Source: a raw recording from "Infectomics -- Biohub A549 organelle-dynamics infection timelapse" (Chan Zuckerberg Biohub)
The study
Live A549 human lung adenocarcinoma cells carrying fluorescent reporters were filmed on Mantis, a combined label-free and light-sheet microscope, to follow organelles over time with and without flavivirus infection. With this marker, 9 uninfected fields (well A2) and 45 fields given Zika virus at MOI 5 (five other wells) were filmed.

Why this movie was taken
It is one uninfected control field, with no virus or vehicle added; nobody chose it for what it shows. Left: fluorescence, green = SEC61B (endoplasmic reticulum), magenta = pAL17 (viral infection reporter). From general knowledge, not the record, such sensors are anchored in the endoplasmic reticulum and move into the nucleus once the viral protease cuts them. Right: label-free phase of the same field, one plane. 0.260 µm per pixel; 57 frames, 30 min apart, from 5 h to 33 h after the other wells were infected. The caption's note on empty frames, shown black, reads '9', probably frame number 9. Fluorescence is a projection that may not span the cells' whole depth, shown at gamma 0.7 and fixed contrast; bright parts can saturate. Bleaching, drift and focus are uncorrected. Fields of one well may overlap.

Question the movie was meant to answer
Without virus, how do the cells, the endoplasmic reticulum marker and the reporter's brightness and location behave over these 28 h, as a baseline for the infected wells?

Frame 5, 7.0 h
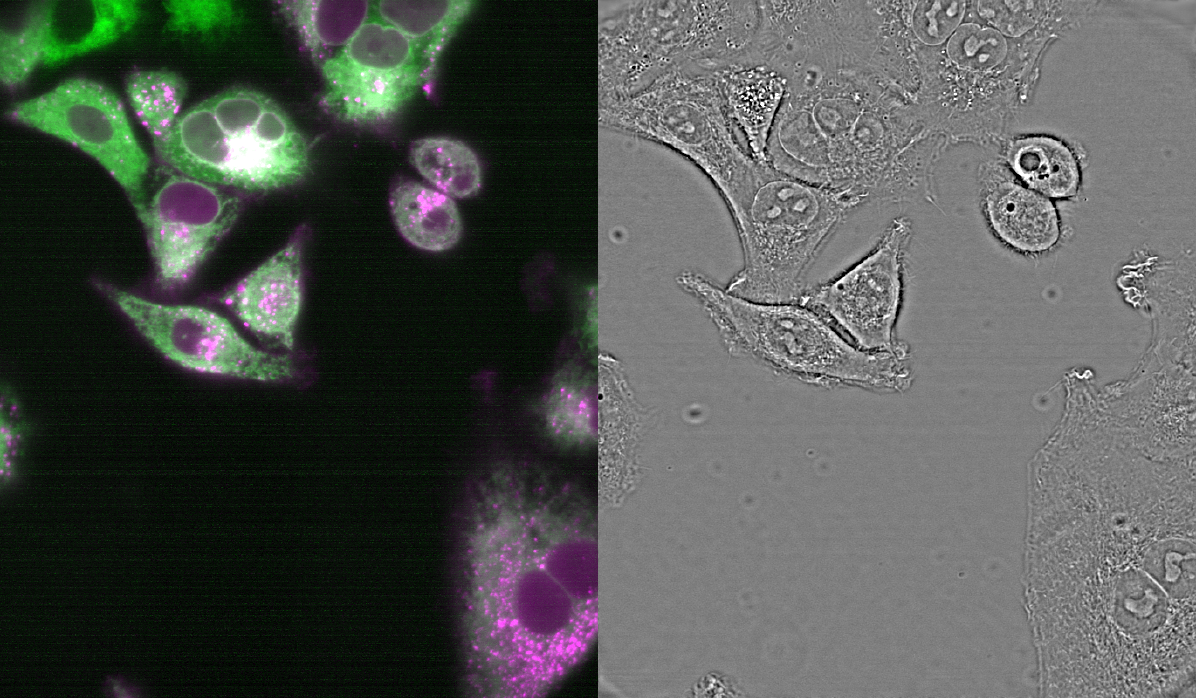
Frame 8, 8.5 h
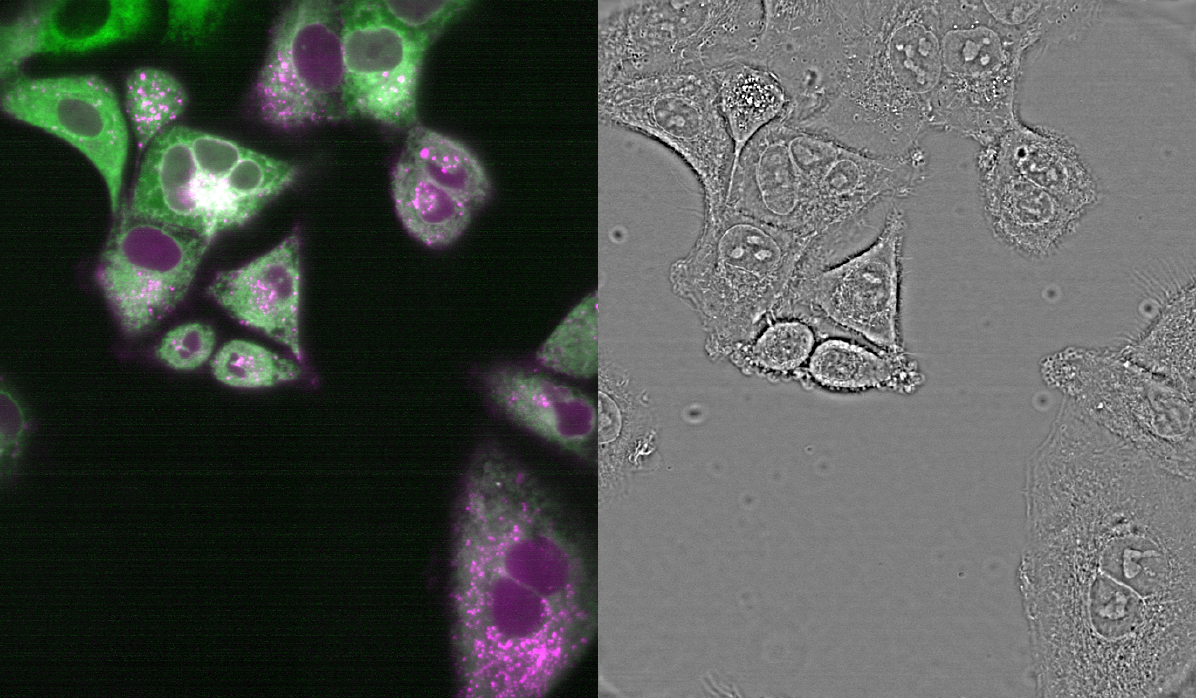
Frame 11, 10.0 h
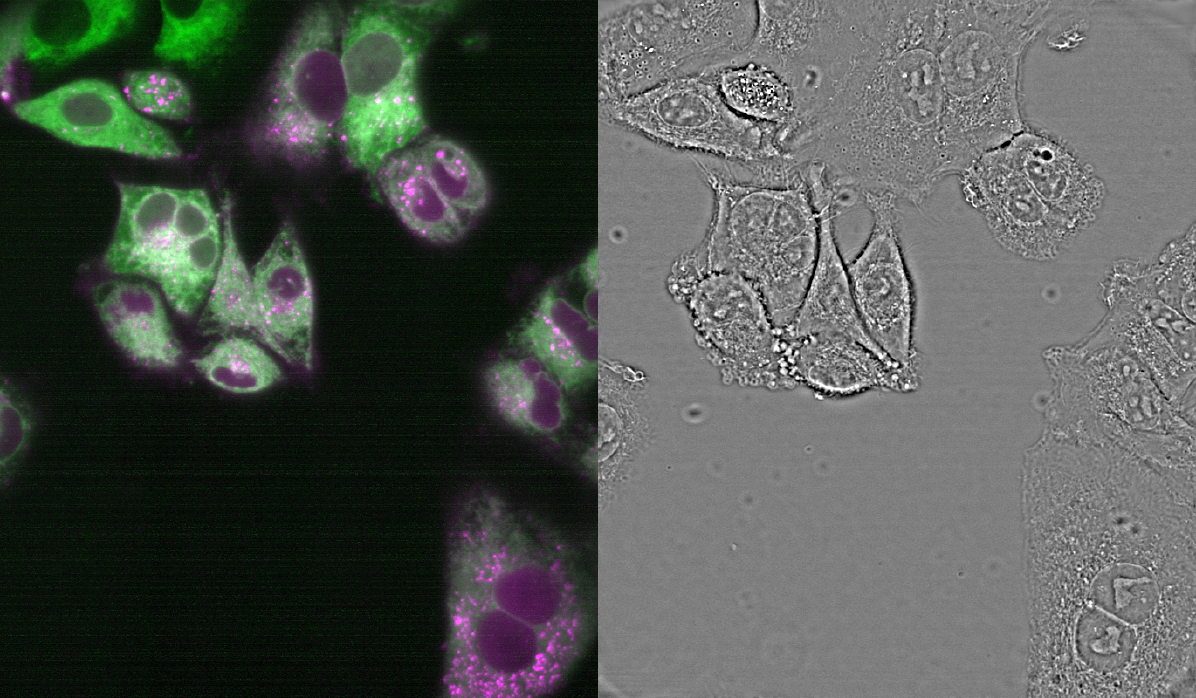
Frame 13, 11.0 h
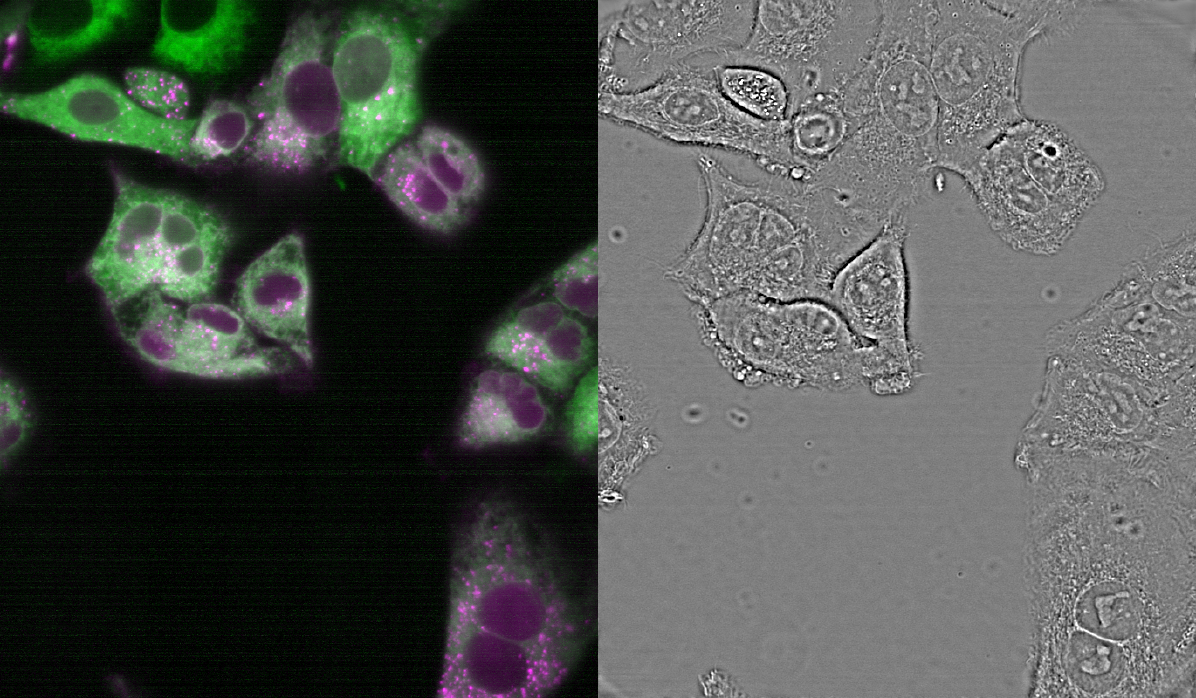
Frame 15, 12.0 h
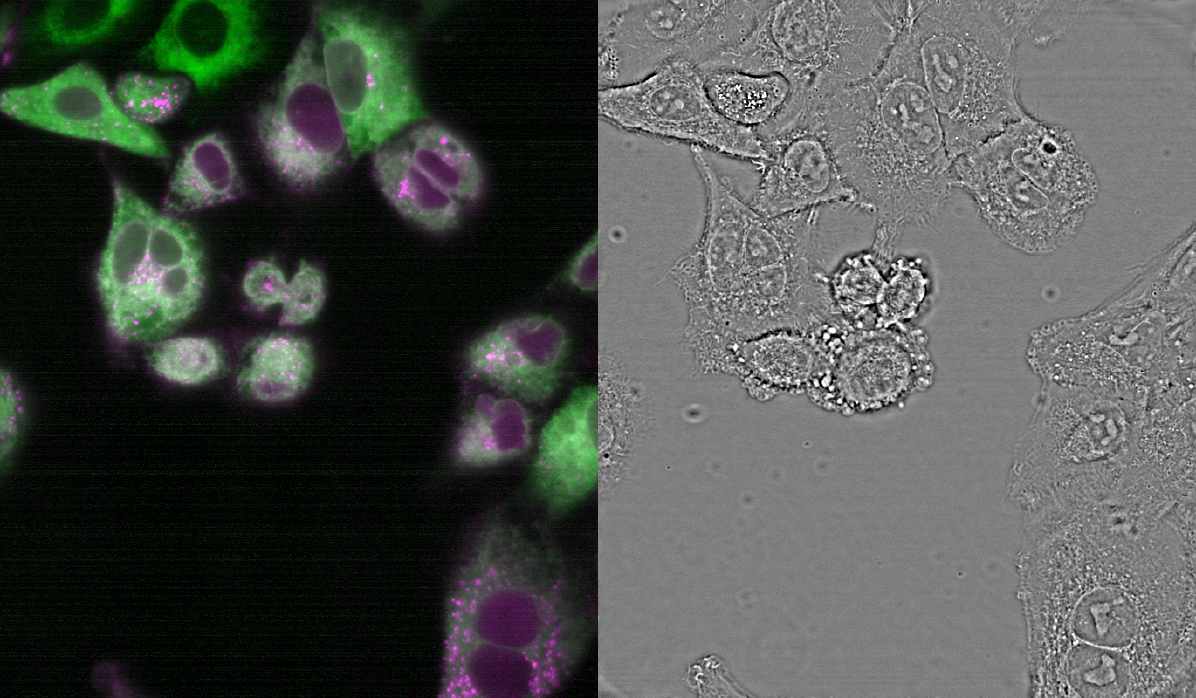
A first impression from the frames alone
The first sister pair ends as two apposed nuclei in apparently continuous cytoplasm and does not divide again. Seen: two daughters form at 7.0 h and flatten together. Their nuclei stay parallel and nearly touching to 33 h. A dark SEC61B-free cleft runs beside the nuclei at about 17-19 h, but from about 21 h the SEC61B field around both nuclei looks continuous. Neither nucleus enters mitosis in the 26 h after birth, whereas a second-division daughter divided again after about 22.5 h. Inference: cytokinesis may have failed late or regressed, making a binucleate cell that arrests. Two tightly overlapping sisters with a normal long cycle remain possible. This would be a spontaneous route to the multinucleate cells already in this field.

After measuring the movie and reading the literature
Sister cells stay side by side, not fused
In the one pair examined, two daughter cells that looked as if they had merged into one cell with two nuclei are best read as still separate: a dark gap lies beside their nuclei and their reporter levels drift apart, while neither divides again in the 26 hours filmed.

The tests that would settle this, a membrane label, a midbody marker and bleaching the ER on one side, cannot be run on the record. What follows concerns one sister pair.

A vacuolated A549 cell in an uninfected field rounds up and is two cells by 7.0 h. The daughters flatten against each other with their nuclei almost touching, and remain so to 33 h. Neither enters mitosis in those 26 h. The first reader proposed that cytokinesis had failed late, leaving one arrested binucleate cell.

The arrangement and the missing second division are real; the merging is not supported. The SEC61B-poor cleft does not vanish at about 21 h. I measured the brightest ER path from one cytoplasm to the other around the nuclei. From 17 h both flanks show a gap in 32 of 33 frames, while paths inside either cell never do. One large cell with two touching nuclei, read as binucleate, shows no gap in 5 of 5 frames, so the measure can recognise continuity. Phase shows a boundary line in many late frames.

The halves also drift apart. Nuclear pAL17 is similar in both (0.88-1.08) until 25.5 h, then falls to 0.66-0.83 in the upper cell in all nine last frames. The pAL17/SEC61B ratio steps at the border more than inside either cell in 14 of 15 late frames, but in only 8 of 18 frames before that. Nuclei sharing one cytoplasm would be expected to stay similar (inference). The overlapping field films the same pair and agrees; it is a technical repeat.

Measurements against this reading: in the first hours, 9.5-16.5 h, both flanks show a gap in only 3 of 15 frames, and in none at 14-16.5 h. An earlier index, discarded because its controls were unreliable, found no gap on the right side late. Projection can make overlapping edges look continuous: another pair, separate before their nuclei met, reads 0.57-1.18. Projection adds light, so it does not readily make a gap, though it may miss a thin bridge outside its depth. A narrow bridge therefore remains possible.

Arrest is undecided: one pair, censored at 26 h, with nuclei that grew about threefold. The comparison is a 19 h doubling time published for A549 controls and a cell of about 22 h whose lineage is plausible, not certain.

The record says nothing of this. Mistaking neighbouring adherent cells for a binucleate one is a published pitfall (PMC11755469), and sisters often remain neighbours in organoids. Nothing new is left beyond one example.

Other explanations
1. Stable binucleate cell from failed or regressed cytokinesis: about 4%. For: early apparent continuity, apposed nuclei, no second division. Against: late cleft, phase line and unequal reporter, not expected in one shared cytoplasm.
2. Sisters still joined by a narrow bridge (delayed abscission): about 6%. For: 30 min sampling and projection would miss it; the nuclei hide the middle of the border. Against: reporter becomes unequal after about 27 h, so exchange would have to be slow by then; before that the data say little.
3. Arrest (independent of 1 and 2): undecided. For: 26 h exceeds the 19 h doubling time of A549 controls and the roughly 22 h comparator. Against: the film is censored at 26 h, one pair only, and the nuclei keep growing. Slow cycling or light stress would suffice.
4. Projection: it could well have produced the EARLY continuity, by overlapping flattened edges. It could not easily make a dark cleft, since it adds light; but it may miss ER outside its depth, so a thin bridge or thin sheet of ER could be lost. Unequal pAL17 could partly come from out-of-focus light around each nucleus.

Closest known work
Nearest, PMC11755469 (opened): two neighbouring mononucleate adherent cells can be mistaken for one binucleate cell, and a cytoplasmic stain resolves it. Same: the present ambiguity, resolved by seeing the cytoplasm. Differs: fixed lens epithelial cells, no lineage. Nothing new remains beyond one live A549 example.
PMC5702049 (opened): about 70% of sisters stay neighbours after division in intestinal organoids. Same: sisters staying adjacent is usual. Differs: organoid epithelium.
PMC4910772 (opened): live imaging of binucleate cells formed by failed cytokinesis after nanotube exposure; virtually no abnormal cells in controls. Differs: a true failure with a cause, other cell line.
PMC6039982 (opened): tracked A549 cells, control doubling time 19 h. Differs: no sister apposition.
PMC6299096 (not opened; search opening only): heterogeneity and lineage correlation of intermitotic times in colon cancer cells.

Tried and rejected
A first cleft index along the line midway between the nuclei went against the cleft on the right (median 1.28 in frames 34-43 and 1.08 in 44-57; left 0.55 and 0.80). It was discarded because its within-cell controls ranged to above 2 and it let nuclear-rim and neighbouring signal in; the widest-path measure replaced it. Automatic nucleus labels failed in many frames; seeded watershed with visual checking replaced them. The cytoplasmic pAL17 level around the nuclei was not used as proof: bright puncta bias it (0.38-0.49 in the large binucleate control). The first segmentation of the separate-pair control failed and was redone; frame 49 merged the nuclei and frame 47 outlined background.

